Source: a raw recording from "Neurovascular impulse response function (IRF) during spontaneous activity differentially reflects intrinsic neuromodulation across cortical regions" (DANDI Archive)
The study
The authors use widefield imaging of dorsal cortex in awake, head-fixed mice to compare spontaneous neuronal calcium, haemoglobin and a neuromodulator (norepinephrine or acetylcholine), while tracking pupil, whisking and body movement.

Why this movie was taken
It is one of many resting-state recordings, not chosen for its content; no stimulus was given. Male Thy1-jRGECO1a mouse with a window over one hemisphere and an implanted electrode array (its edges may show); anterior up, though the picture may be rotated or mirrored. Left: population calcium (jRGECO1a). Middle: acetylcholine (GRAB-ACh). Right: total haemoglobin (blood volume). Same field in each; brighter is more, relative to each pixel's median over the clip. The 54 s excerpt has 181 frames, about 0.3 s apart; in the middle and right panels every second frame is interpolated. Maps are smoothed; fluorescence is corrected for haemoglobin absorption, but vessel artefacts can remain; motion and bleaching are uncorrected. Single cells are not resolved; spatial scale not recorded. Pupil was wide until about 8 s, small from about 10 to 36 s, then larger but variable; whisking and movement rose from about 36 s.

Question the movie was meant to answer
How do spontaneous calcium, acetylcholine and blood volume vary across cortex and with behavioural state, and how are they related?

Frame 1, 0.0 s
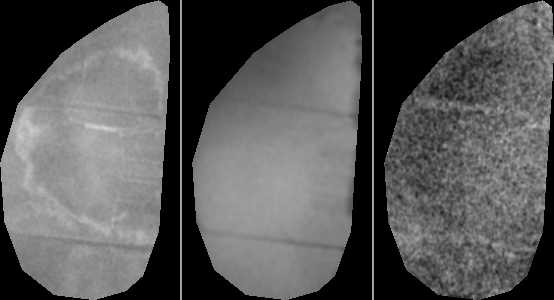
The dorsal cortex of an awake mouse is running without any stimulus, followed through three linked parts. Excitatory neurons, mainly pyramidal cells, carry Thy1-driven jRGECO1a, so the calcium map pools spiking and dendritic activity from many cells. Basal forebrain axons supply most cortical acetylcholine, which GRAB-ACh reports outside the cells; in other work, cholinergic axon activity rises with pupil dilation, whisking and locomotion (PMC5105162, PMC10238096) and favours a cortex with less slow, synchronous activity. Total haemoglobin follows blood volume, set largely by arterioles that dilate about a second after local activity and also respond to neuromodulators. The recording asks how these three covary as arousal changes.

At this moment the pupil is wide, suggesting an aroused animal. Acetylcholine is above its median everywhere, but unevenly: more than 20% over middle and posterior cortex, about 8% anterolaterally. Neuronal calcium is slightly raised and fairly uniform, with no regional wave; the thin curved rim is too sharp to be a separate band of active neurons and is probably a property of the preparation. Blood volume is low overall, most in an anterolateral patch overlapping the smallest acetylcholine rise. Less haemoglobin should brighten the sensor, so simple absorption predicts the opposite overlap; one frame cannot show which signal leads.

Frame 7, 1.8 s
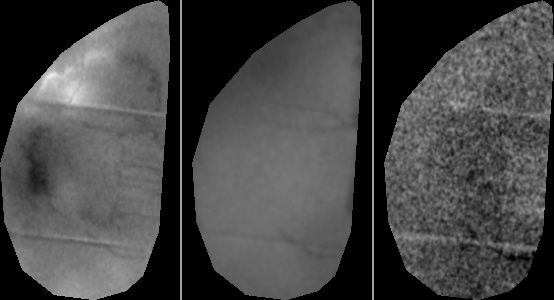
Excitatory neurons across most of the hemisphere are active at first, and a lateral population, possibly whisker somatosensory cortex, adds a brief burst before relative quiet. Lateral jRGECO1a rises by 0.6 s, stays high until about 1.2 s, then collapses and is about 4% below its median by 1.8 s. Anterolateral calcium peaks later, near 1.5 s, and is still raised, suggesting sequential recruitment through cortico-cortical or thalamic drive. The fixed rim brightens and dims with the cortex on either side of it, so it exaggerates these swings rather than creating them.

Acetylcholine does not follow the burst: it falls smoothly by about half, from 18 to 9% above median, while the pupil stays wide. Cholinergic release is probably waning as transmitter and sensor clear.

Blood volume falls broadly by 1.2 s, to about 1 uM below median, although calcium is raised everywhere at 0.3 to 0.6 s. Falling blood volume should brighten the sensor, so absorption does not explain the acetylcholine loss. By 1.8 s blood volume is recovering first anterolaterally and along the lateral side, where calcium is strongest, and remains lowest centrally and posteriorly; the early fall probably reflects vascular tone set before the clip began.

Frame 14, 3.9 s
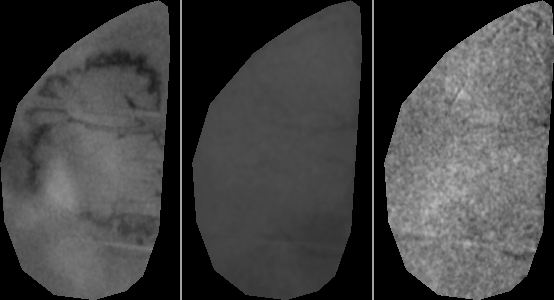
Excitatory neurons fire in brief local bursts on a falling baseline while blood volume recovers across the cortex and acetylcholine keeps falling. Anterolateral jRGECO1a stays raised until 2.4 s, when a separate lateral focus joins it. Both have faded by 3.0 s, leaving calcium about 2 to 3% below median over most of the cortex, with only short local flares at 3.6 and 3.9 s. The sharp dark arcs mark the same fixed line that was bright earlier; the cortex beside them has dimmed too, so they exaggerate a real fall in activity.

Blood volume is highest anterolaterally from 2.4 to 3.3 s, about a second after the calcium peak there, which fits neurovascular coupling. By 3.9 s the rise includes the previously low centre. No equally widespread calcium increase precedes it within the last second or two, so arteriolar tone or other state signals may contribute.

Acetylcholine has become low and nearly uniform although the pupil is still wide, probably because cholinergic drive is waning. Falling acetylcholine against rising blood volume argues against simple co-variation here.

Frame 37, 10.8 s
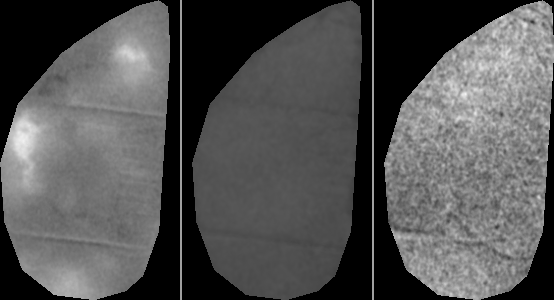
Excitatory neurons shift to stronger, more separated bursts divided by broad pauses, starting while the pupil is still wide and continuing as it shrinks after about 8 s. Posterior jRGECO1a bursts at 5.1 s; calcium is low everywhere at 5.7 s; anterolateral cortex bursts at 6.9 s; lateral and anteromedial cortex are strongly active together at 7.5 to 7.8 s; and calcium drops broadly again at 8.1 s. At 9.6 s only anterolateral cortex is active, and by 10.8 s anteromedial and lateral foci have replaced it. Such alternation suits slower, more synchronous activity, probably from recurrent cortical and thalamic loops. The dark arcs brighten segment by segment when nearby calcium is high, so they carry local neuronal signal, exaggerated.

Blood volume falls broadly by 8.4 s, but rises posteriorly at 7.2 s and anteriorly by 10.8 s, each about a second after local calcium activity, consistent with neurovascular coupling.

Acetylcholine bottoms out at 6.0 s, then returns in two abrupt pulses: one by 6.6 s, about 8% in posterolateral and central cortex, and another by 10.2 s, about 6 to 8% and strongest anteromedially. Cholinergic axons thus seem able to release regionally, even as the pupil narrows.

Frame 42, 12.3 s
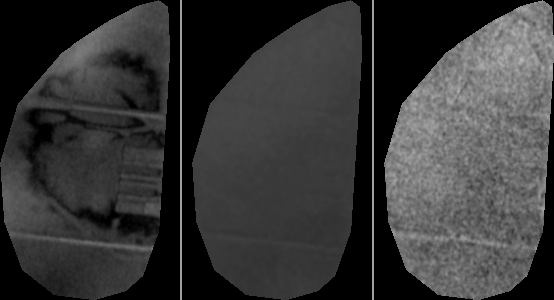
Excitatory neurons complete a burst-and-pause cycle across the hemisphere, as expected of the synchronous, low-arousal activity now accompanying a small pupil. jRGECO1a fades from the anteromedial focus by 11.4 s while lateral activity shifts anteriorly and posteromedial cortex rises. Anterior, lateral and posterior populations are then raised together at 11.7 s; activity contracts to lateral cortex at 12.0 s, and by 12.3 s calcium is about 6% below median almost everywhere. The loss within about 0.6 s suggests a shared drop in firing, perhaps a cortical down state, though electrical recordings are needed to show one.

The curved contours flip from bright to dark exactly with the cortex on both sides, so they magnify the local signal and the pause is real, though shallower than their darkest line suggests; straight-edged medial blocks mark the array and not a cortical area.

Acetylcholine slips down almost uniformly, losing the whole of its earlier pulse and now agreeing better with low arousal. Blood volume becomes higher laterally than centrally and posteromedially about a second after the lateral burst, again consistent with neurovascular coupling.

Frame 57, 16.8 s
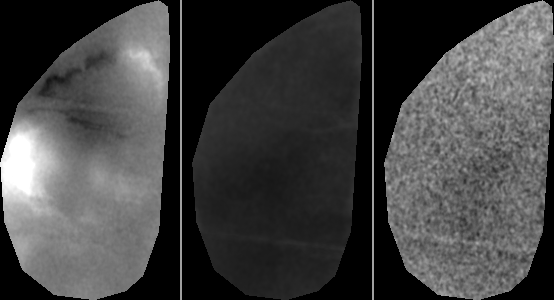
Excitatory neurons alternate between bursts and widespread quiet while the pupil is small, faster than once a second. After partial activity medially at 13.2 s, calcium is low across the cortex at 13.5 s. Activity returns anterolaterally by 13.8 s, while central and posterior cortex is silent at 14.1 to 14.4 s. Lateral and anteromedial foci at 15.0 s give way to another broad low at 15.6 s. A lateral population, possibly whisker or other somatosensory cortex, bursts at 16.2 s, is cut off by a deep shared pause at 16.5 s, about 6% below median, and bursts again more strongly at 16.8 s, with anteromedial cortex. Such shared pauses fit slow synchronous low-arousal dynamics; with one frame per 0.3 s, their true rhythm may be faster.

Blood volume dips posterolaterally at 14.4 to 15.6 s, one to two seconds after calcium was low there, so vascular tone seems to follow reduced firing as well as bursts. No clear lateral rise accompanies the new burst, as expected if dilation lags.

Acetylcholine keeps falling, lowest in central and posterior cortex, without tracking individual bursts. This suggests waning cholinergic drive, perhaps with some bleaching.

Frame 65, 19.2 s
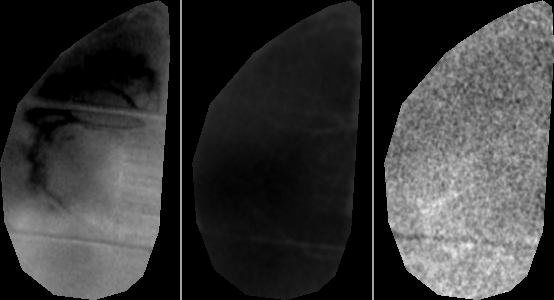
Excitatory neurons pass the lateral burst toward posterior cortex, continuing the slow, synchronous pattern seen while the pupil is small. jRGECO1a fades laterally by 17.1 s as more central cortex brightens, and a posterior focus, possibly visual cortex, appears by 17.7 s. Central and posterior populations are active together at 18.0 s; by 18.9 s activity is mainly posterior, and by 19.2 s it is fading there while anterior calcium is very low. This could be travelling activity or sequential recruitment through cortico-cortical and thalamic connections. The anterior loss spans the whole frontal field, including cortex away from the fixed contours, so it is a real drop in firing, deepened only along those lines.

Blood volume now shows the lagged response missing at 16.8 s: it rises from 18.3 s and is highest posterolaterally and posteriorly by 18.9 to 19.2 s, one to two seconds after the posterior burst, supporting neurovascular coupling. Acetylcholine sinks further, most in central-lateral cortex, so waning cholinergic tone accompanies these bursts without following their path.

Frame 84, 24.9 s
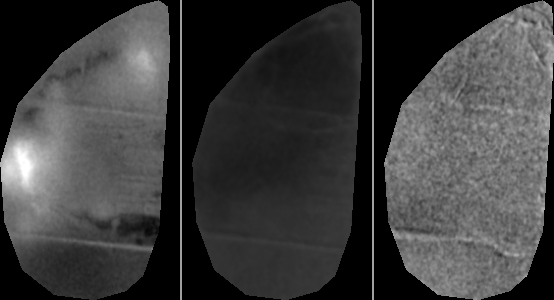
Lateral excitatory neurons fire repeated strong bursts, handing activity back and forth with posterior and central cortex, as the pupil stays small. Posterior and central jRGECO1a is high at 20.7 s, lateral cortex at 21.6 s, posterolateral cortex at 21.9 s, and lateral cortex again, more widely, at 22.5 to 22.8 s, up to 10% above median. A deep shared pause follows at 23.4 s, about 6.5% below median, before lateral cortex recovers and bursts again by 24.9 s with anteromedial cortex. Linked somatosensory and motor areas could be co-recruited, but these identities are guesses.

Blood volume stays high posteriorly to 20.4 s, then evens out. Lateral blood volume climbs between 21.0 and 23.4 s, following the lateral bursts, and then drops broadly by 24.6 s, about a second after the shared pause. Coupling thus follows both excitation and silence, although each vascular response blends several bursts.

Acetylcholine rises in two abrupt regional pulses: posterior cortex gains about 8% by 20.4 s, and central and posterolateral cortex about 7% by 23.4 s, while anterior cortex changes little or less. Anterior and posterior release thus diverge, and bleaching cannot explain the whole decline. Blood volume changes by well under 1 uM, too little to account for either pulse.

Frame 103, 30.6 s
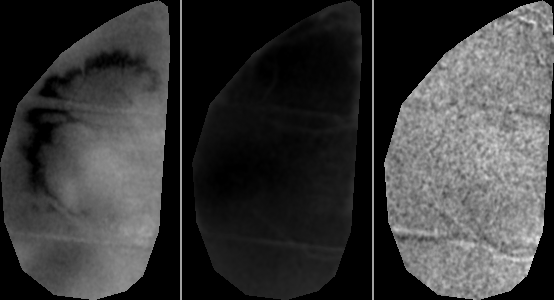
Excitatory neurons sweep a large burst from posterolateral into anterior cortex, and blood volume follows. jRGECO1a is high laterally at 25.2 s, posterolaterally and centrally at 25.5 s, and in anterior and anterolateral cortex at 25.8 s, when posterior cortex is already low; the burst has subsided by 26.7 s. Smaller volleys follow: lateral at 27.9 s, posterolateral at 28.8 s, then a broad low at 29.4 s and a posterior burst at 30.0 s before calcium is low again at 30.6 s. Different networks thus take turns while the pupil stays small, separated by shared pauses.

Blood volume is near or below median until 25.8 s, then rises laterally by 26.4 s and anteriorly by 27.0 s, about a second after the bursts there, as neurovascular coupling predicts.

Acetylcholine stays divided: anterior cortex sinks steadily, while posterior cortex pulses up by about 5% at 27.0 s and then falls too, leaving the lowest level so far in anterior and central-lateral cortex. The pulse decays over seconds, so the recovery I linked to rising release was phasic and did not last. Acetylcholine keeps falling after blood volume stops rising, favouring waning cholinergic tone over absorption.

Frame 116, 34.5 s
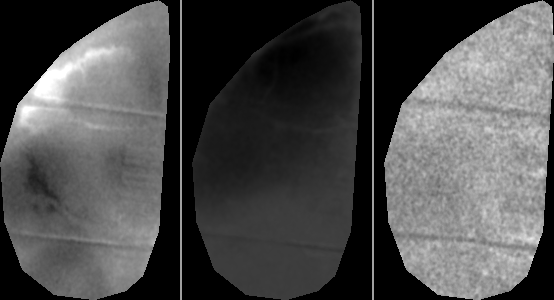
Acetylcholine starts to recover while the pupil is still small. GRAB-ACh reaches its lowest level near 31.8 s, lifts slightly posteriorly by 33.0 s, then jumps between 33.6 and 34.2 s by 7 to 8% in central and posterolateral cortex and 5% posteriorly; anteromedial cortex rises only 3% and the anterolateral margin not at all. Basal forebrain projections are topographic in other work (PMC4837153), so a subset serving these regions may be releasing. The jump resembles the earlier regional pulses, so it need not announce arousal. Blood volume rises at the same time, which should dim the sensor, so absorption cannot explain it.

Excitatory neurons still alternate between regions: jRGECO1a is high posterolaterally at 31.2 s, centrally and medially at 31.8 s, anterolaterally and laterally at 33.3 s, and posteriorly at 33.6 s. A partial low at 34.2 s precedes a new anterolateral burst at 34.5 s, so low-arousal bursting has not yet stopped.

Blood volume dips at 31.2 to 31.8 s, recovers laterally and posteriorly by 32.4 s, about a second after the posterolateral burst, and is highest anterolaterally by 34.2 to 34.5 s, again fitting lagged neurovascular coupling.

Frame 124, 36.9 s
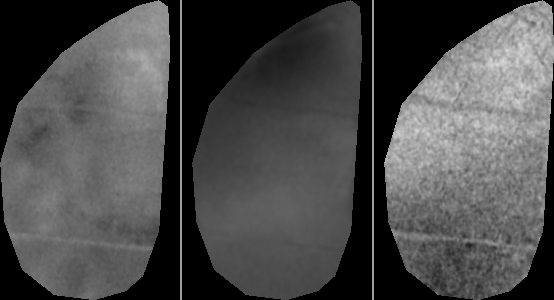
The cortex begins to leave its low-arousal state: a large calcium burst comes first, then acetylcholine rises as whisking and movement begin at about 36 s. Anterolateral excitatory neurons finish one burst by 35.4 s, then lateral and anterior populations fire a much larger one at 36.0 to 36.3 s, perhaps whisker sensorimotor cortex engaged by movement. It shrinks to anteromedial and patchy central-lateral activity by 36.6 s, leaving calcium much more even by 36.9 s, as expected if arousal desynchronises cortex, although one quiet moment is not proof.

GRAB-ACh changes little until 36.0 s and lifts by 2 to 4% in anteromedial and central cortex by 36.6 s, with almost no posterior change, before brightening broadly at 36.9 s. The earlier posterior predominance is therefore not how this rise begins; wider basal forebrain release is likelier. The pupil has not yet enlarged.

Blood volume dips posterolaterally from 35.4 s, then falls to about 1 uM below median across posterior cortex at 36.6 s while staying raised anteriorly. Posterior calcium was low, strongly so at 35.1 s, but less deeply than such a vascular fall would need, so arousal-linked vasoconstriction may add to local coupling.

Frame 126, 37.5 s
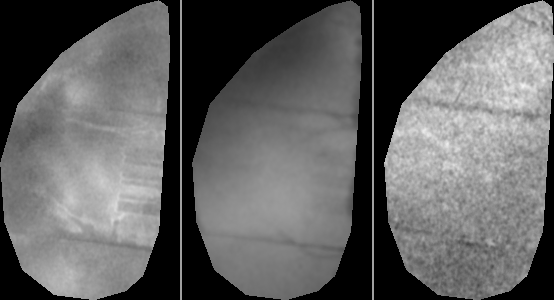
Cholinergic drive strengthens sharply as the animal starts to move: GRAB-ACh climbs by more than 10% within 0.6 s in every region, most in central and posterolateral cortex and least along the anterolateral margin. All regions take off together, so they differ in the size of the rise and not clearly in its onset. Posterior blood volume recovers over the same interval, which should dim rather than brighten the sensor. Absorption effects at movement onset are about 1% in other work (PMC12119086), so increased basal forebrain release is the likelier cause.

Excitatory neurons remain regionally patterned, but gently. jRGECO1a is raised in anterolateral and lateral populations at 37.2 s, then fades laterally as central and posteromedial cortex becomes active by 37.5 s, perhaps as sensorimotor activity engages association or visual areas. These foci reach only about 5% above median and no region drops into a pause, in keeping with weaker synchrony. The sharp medial bands are array edges and should not be read as neuronal firing.

Blood volume evens out as posterior cortex partly refills. The earlier posterior fall covered a broad region for at least one full measurement, too extensive for a small image shift, so a brief constriction remains plausible.

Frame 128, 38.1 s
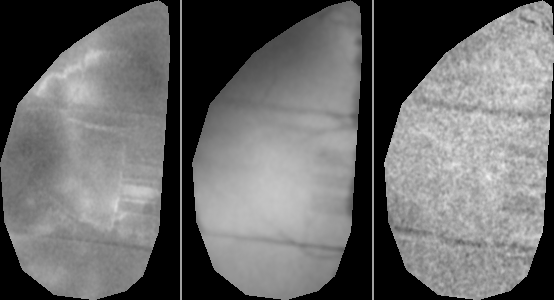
Basal forebrain cholinergic axons are probably releasing more strongly as movement continues: GRAB-ACh rises again over 0.6 s, most in central and posterior cortex, and now also lifts in anteromedial and lateral cortex, leaving the anterolateral margin lowest. Release therefore looks global but graded, perhaps through differences in axon recruitment, innervation or sensor expression. Posterior blood volume rises at the same time, so reduced haemoglobin absorption again cannot explain it.

Excitatory neurons do not share this broad rise. jRGECO1a strengthens in a compact anterolateral population by 37.8 s and remains high at 38.1 s, while lateral cortex sits near its median and central and posteromedial activity persists more weakly. This could be whisker or orofacial sensorimotor cortex staying engaged while its neighbours quieten. The bright jagged rim beside it magnifies the same local activity.

Blood volume becomes nearly uniform as posterior cortex refills and anterior cortex eases down. The refilling may partly be a response to recent posterior activity.

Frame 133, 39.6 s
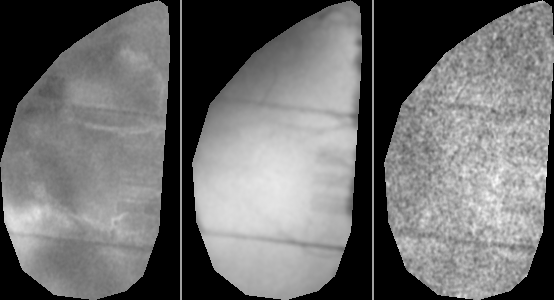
Cholinergic tone keeps building during movement, but more slowly: GRAB-ACh climbs until about 39.0 s, then nearly levels off near 30% above median. It is highest in central cortex, now clearly raised anteromedially, and still lowest at the anterolateral margin. Sustained basal forebrain release is likely, with slow transmitter clearance and sensor kinetics smoothing it; the pupil begins to enlarge only now, after acetylcholine.

Excitatory neurons remain regionally patterned despite this high acetylcholine. Anterolateral jRGECO1a holds near 5% until 39.0 s and fades by 39.6 s, as a weak anteromedial focus appears. A second population lights up posterolaterally at 38.4 s, shifts toward the lateral margin by 39.0 s, dips and brightens again by 39.6 s, perhaps in auditory or lateral visual cortex. Lateral cortex between these foci stays close to its median rather than falling into a pause.

Blood volume peaks in central and posteromedial cortex at about 39.0 s, roughly a second after strong activity there, consistent with neurovascular coupling. Its anterior fall by 39.6 s despite the anterolateral activity fits less well, so arousal-linked vasoconstriction may contribute.

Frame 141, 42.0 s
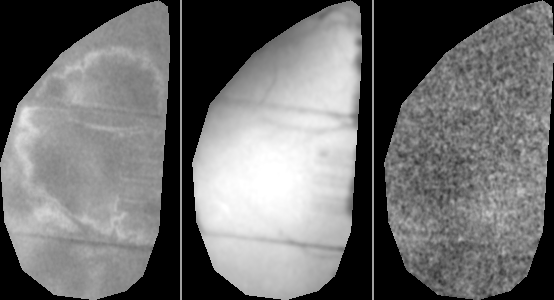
Cholinergic tone surges again as the animal moves most and its pupil widens: GRAB-ACh climbs by 40.8 s and is intense across central and posterior cortex by 42.0 s, near 50% above median centrally, with lateral and anteromedial cortex gaining most and the anterolateral margin still lowest. The near-levelling at 39.6 s was therefore only a pause. The rise starts before the main loss of blood volume, and that loss is far too small to account for it, so basal forebrain release is the likely driver.

The posterolateral excitatory population peaks at 39.9 s, then fades by 41.1 s. Regional activity becomes fairly even by 42.0 s, slightly above median everywhere, with no broad pause at any point, as expected of an arousal-linked loss of synchrony. The fixed contour magnifies this modest, shared elevation into a bright line.

Blood volume falls first in central-lateral and anterior cortex, while posterolateral cortex stays fuller after its burst, fitting neurovascular coupling. By 42.0 s it is below median everywhere although calcium is raised everywhere, so local coupling has been overridden, probably by arousal-linked vasoconstriction, possibly noradrenergic.

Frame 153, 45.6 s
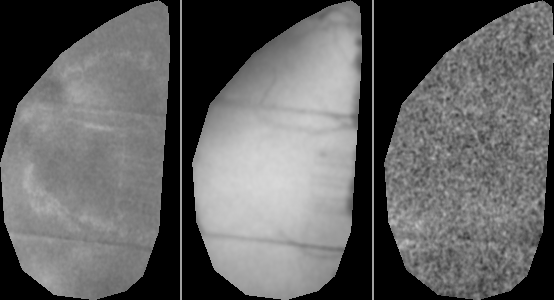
Cholinergic tone passes its peak, at about 42.6 s, and begins to fall, with movement easing and the pupil about to narrow. GRAB-ACh drops from about 40 to 31% above median by 44.4 s, rebounds in every region at 45.0 s, and falls again, leaving the earlier gradient. Basal forebrain release is probably easing, with a brief new volley. Acetylcholine falls when blood volume dips at 44.4 s and both rise at 45.0 s, the reverse of what absorption would produce.

Excitatory neurons brighten posterolaterally and posteriorly at 42.3 s, and a second posterolateral and lateral population peaks at 44.7 s, just before the acetylcholine rebound. Between these, calcium eases to about median without the deep shared pauses seen when the pupil was small, so activity here varies by gentle elevations. The foci extend well beyond the contour, which only magnifies them.

Blood volume recovers slightly from 43.2 s, most posteriorly by 43.8 s, one to two seconds after the posterior activity, but overall it stays below median although calcium is above it. Local coupling therefore still operates on a vascular tone that arousal has probably lowered.

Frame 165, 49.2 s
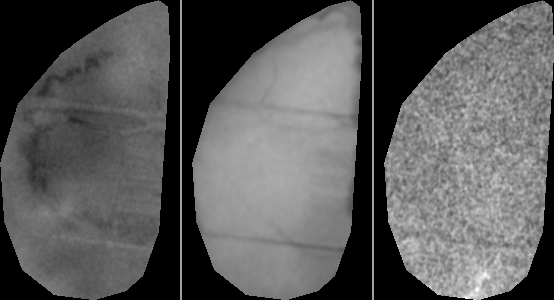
Posterior excitatory neurons, possibly in visual cortex, fire a strong, brief burst, and then the cortex makes its first broad dip since movement began. jRGECO1a rises weakly posteriorly at 46.2 to 46.5 s, becomes intense at 47.4 to 47.7 s, and fades by 48.0 s. Lateral cortex peaks next, at 48.0 s, a posterolateral population follows at 48.6 s, and by 49.2 s calcium is 2 to 4% below median over most of the cortex. Synchronous dynamics may be returning as movement subsides.

GRAB-ACh rebounds at 46.2 s, and between 46.8 and 48.0 s it holds steady over most cortex while rising 5 to 9% in anterolateral cortex, which reaches its highest level of the clip so far. This looks like a local release event where earlier rises were weakest. Only after 48.0 s does acetylcholine fall steeply everywhere, flattening its gradient; it keeps falling as blood volume eases at 49.2 s, favouring reduced release and clearance.

Blood volume rises broadly from 46.8 s, too early for the main burst, so the weaker posterior activity or a state-linked component may start it. A branching posterior vessel, probably a dilating pial arteriole, then stands out from 48.0 s, within about a second of the burst, fitting neurovascular coupling.

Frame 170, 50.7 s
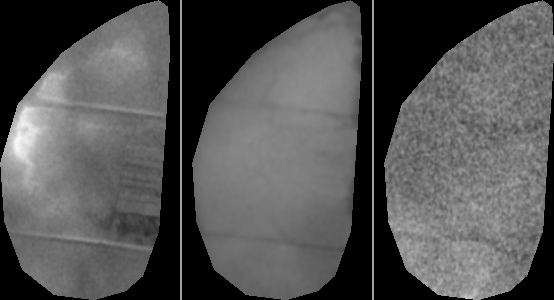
Excitatory neurons go through a deep pause and then fire a strong lateral burst, as cholinergic tone drains away. After a brief lateral lift at 49.5 s, jRGECO1a drops across lateral and anterior cortex at 49.8 s. It recovers anteriorly first, a lateral focus appears at 50.4 s, and by 50.7 s lateral and anterolateral cortex is intense, with a weaker anteromedial focus. Whisker and motor areas may be co-recruited as neurons rebound from shared quiet. The dark contours exaggerate the pause, and the straight-edged medial blocks are probably array or motion artefact.

GRAB-ACh falls steadily and almost uniformly, erasing most of its posterior gradient. Blood volume falls too, which should brighten the sensor, so reduced release and transmitter clearance are the likelier cause.

Blood volume drops in anterior and central-lateral cortex, one to two seconds after calcium was low in central-lateral cortex, but stays higher posteriorly, where the dilated vessel fades. Any vascular response to the new burst has yet to appear.

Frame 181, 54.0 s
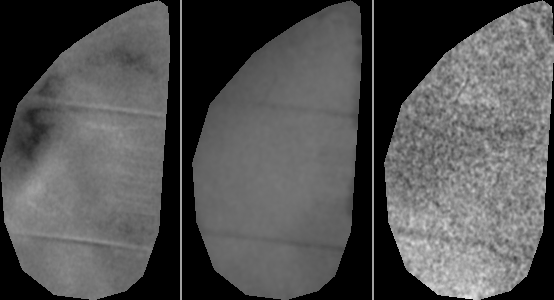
Anterolateral and lateral excitatory neurons alternate quickly between bursts and pauses as cholinergic tone drains toward an intermediate level and the pupil stays smaller than at its peak. jRGECO1a collapses laterally and anteriorly by 51.3 s; anterolateral cortex bursts alone at 51.6 s; calcium is lowest across central-lateral cortex at 51.9 s. Lateral cortex recovers by 52.2 s while anterolateral cortex stays low, and by 52.8 s these neighbours have swapped; lateral cortex brightens again at 53.4 s and is low at 54.0 s. Cycles of about a second or less suit synchronous dynamics, probably through recurrent cortical and thalamic loops, and the contours magnify both extremes. They have returned although acetylcholine is still above median and some whisking continues.

GRAB-ACh falls in steps, with a small posterior and central pulse at 51.6 s, to a nearly uniform level about 10% above median. It does not rebound when blood volume drops at 53.4 s, favouring waning release over absorption.

Blood volume rises by 51.9 s, about a second after the lateral burst, but most posteriorly, where no matching burst occurred. It then falls centrally by 53.4 s, following the calcium low, and partly recovers by 54.0 s. Local coupling thus explains only part of the vascular pattern; vascular state probably adds the rest.

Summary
Excitatory neurons, basal forebrain cholinergic axons and blood vessels act on different scales here. Calcium forms regional bursts lasting under a second, acetylcholine combines a slow, brain-state tide with brief regional pulses, and blood volume adds delayed local responses to wider shifts of tone.

At 0.0 s, with a wide pupil, acetylcholine is high, calcium fairly even and blood volume low. Acetylcholine then wanes, and broad calcium pauses appear by 5.7 s, before the pupil shrinks. Until about 36 s, large bursts alternate among lateral, anterior and posterior cortex, separated by shared lows such as 8.1, 12.3, 16.5 and 23.4 s. Acetylcholine is lowest near 31.8 s. A large calcium burst at 36.0 s, at movement onset, precedes a rise in acetylcholine that starts almost together in all regions by 37 s and peaks at 42.6 s, ahead of or with the pupil. From 36.9 to 48.9 s calcium fluctuates about half as much as before, with weak foci and no broad pause. As movement subsides, acetylcholine falls, and pauses return from 49.2 s. By 54.0 s acetylcholine is uniform and intermediate, well above its level at 16.8 or 34.5 s, which argues against simple bleaching.

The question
Partly answered. Calcium varies by region and from burst to burst, and its synchronous swings shrink in the moving, high-acetylcholine state, as low-frequency activity does in engaged mice (PMC7758730). Acetylcholine tracks behavioural state better than individual bursts, though not exactly: it fell while the pupil was still wide, and it was still raised when pauses returned. Its changes of tens of per cent are far beyond any effect of blood volume changes near 1 uM. Blood volume follows local calcium most closely after about 0.9 to 1.2 s, for bursts and pauses alike, with moderate correlation. This relation fails when arousal is high: from about 42 to 47 s blood volume is low although calcium is raised. Yet blood volume rose with acetylcholine at 37 to 39 s, and another recording of this mouse begins with both high, so the two have no fixed sign. One transition, a calcium rate of one frame per 0.3 s and acetylcholine and blood volume at half that rate prevent firm causal claims.

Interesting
1. Acetylcholine rises in abrupt pulses of about 5 to 8%, each in a different region: posterolateral at 6.6 s, anteromedial at 10.2 s, posterior at 20.4 s, central and posterolateral at 23.4 and 34.2 s, anterolateral at 48.0 s. The movement-linked rise, by contrast, starts everywhere at once and differs mainly in size. Subsets of cholinergic axons may release locally between global volleys; heterogeneity beside a shared state signal has been reported in cholinergic axons (PMC10238096). Confidence is high for the pulses, low for the cause. Imaging cholinergic axons alongside a ligand-insensitive sensor would test it.

2. The bright or dark contour in calcium behaves as a fixed amplifier: it follows the cortex on both sides with no delay and larger amplitude, so it is neither a band of special neurons nor motion. At 0.0 and 42.0 s it outlines a modest, even elevation of calcium. Confidence is high for the amplification, low for its origin, perhaps uneven baseline fluorescence. A calcium-insensitive red fluorophore and the array recordings could settle it.

3. Blood volume falls below what local calcium predicts at 36.6 s posteriorly and everywhere at 42 to 47 s, and exceeds it posteriorly at 52.2 s. Arousal may constrict vessels across cortex, and its withdrawal may let them refill; blood volume is also lower in wakefulness than in sleep (PMC7758068). Confidence is moderate for the mismatch, low for a noradrenergic cause, since norepinephrine was not imaged here. Adrenergic blockers with two-photon diameter measurements would test it.

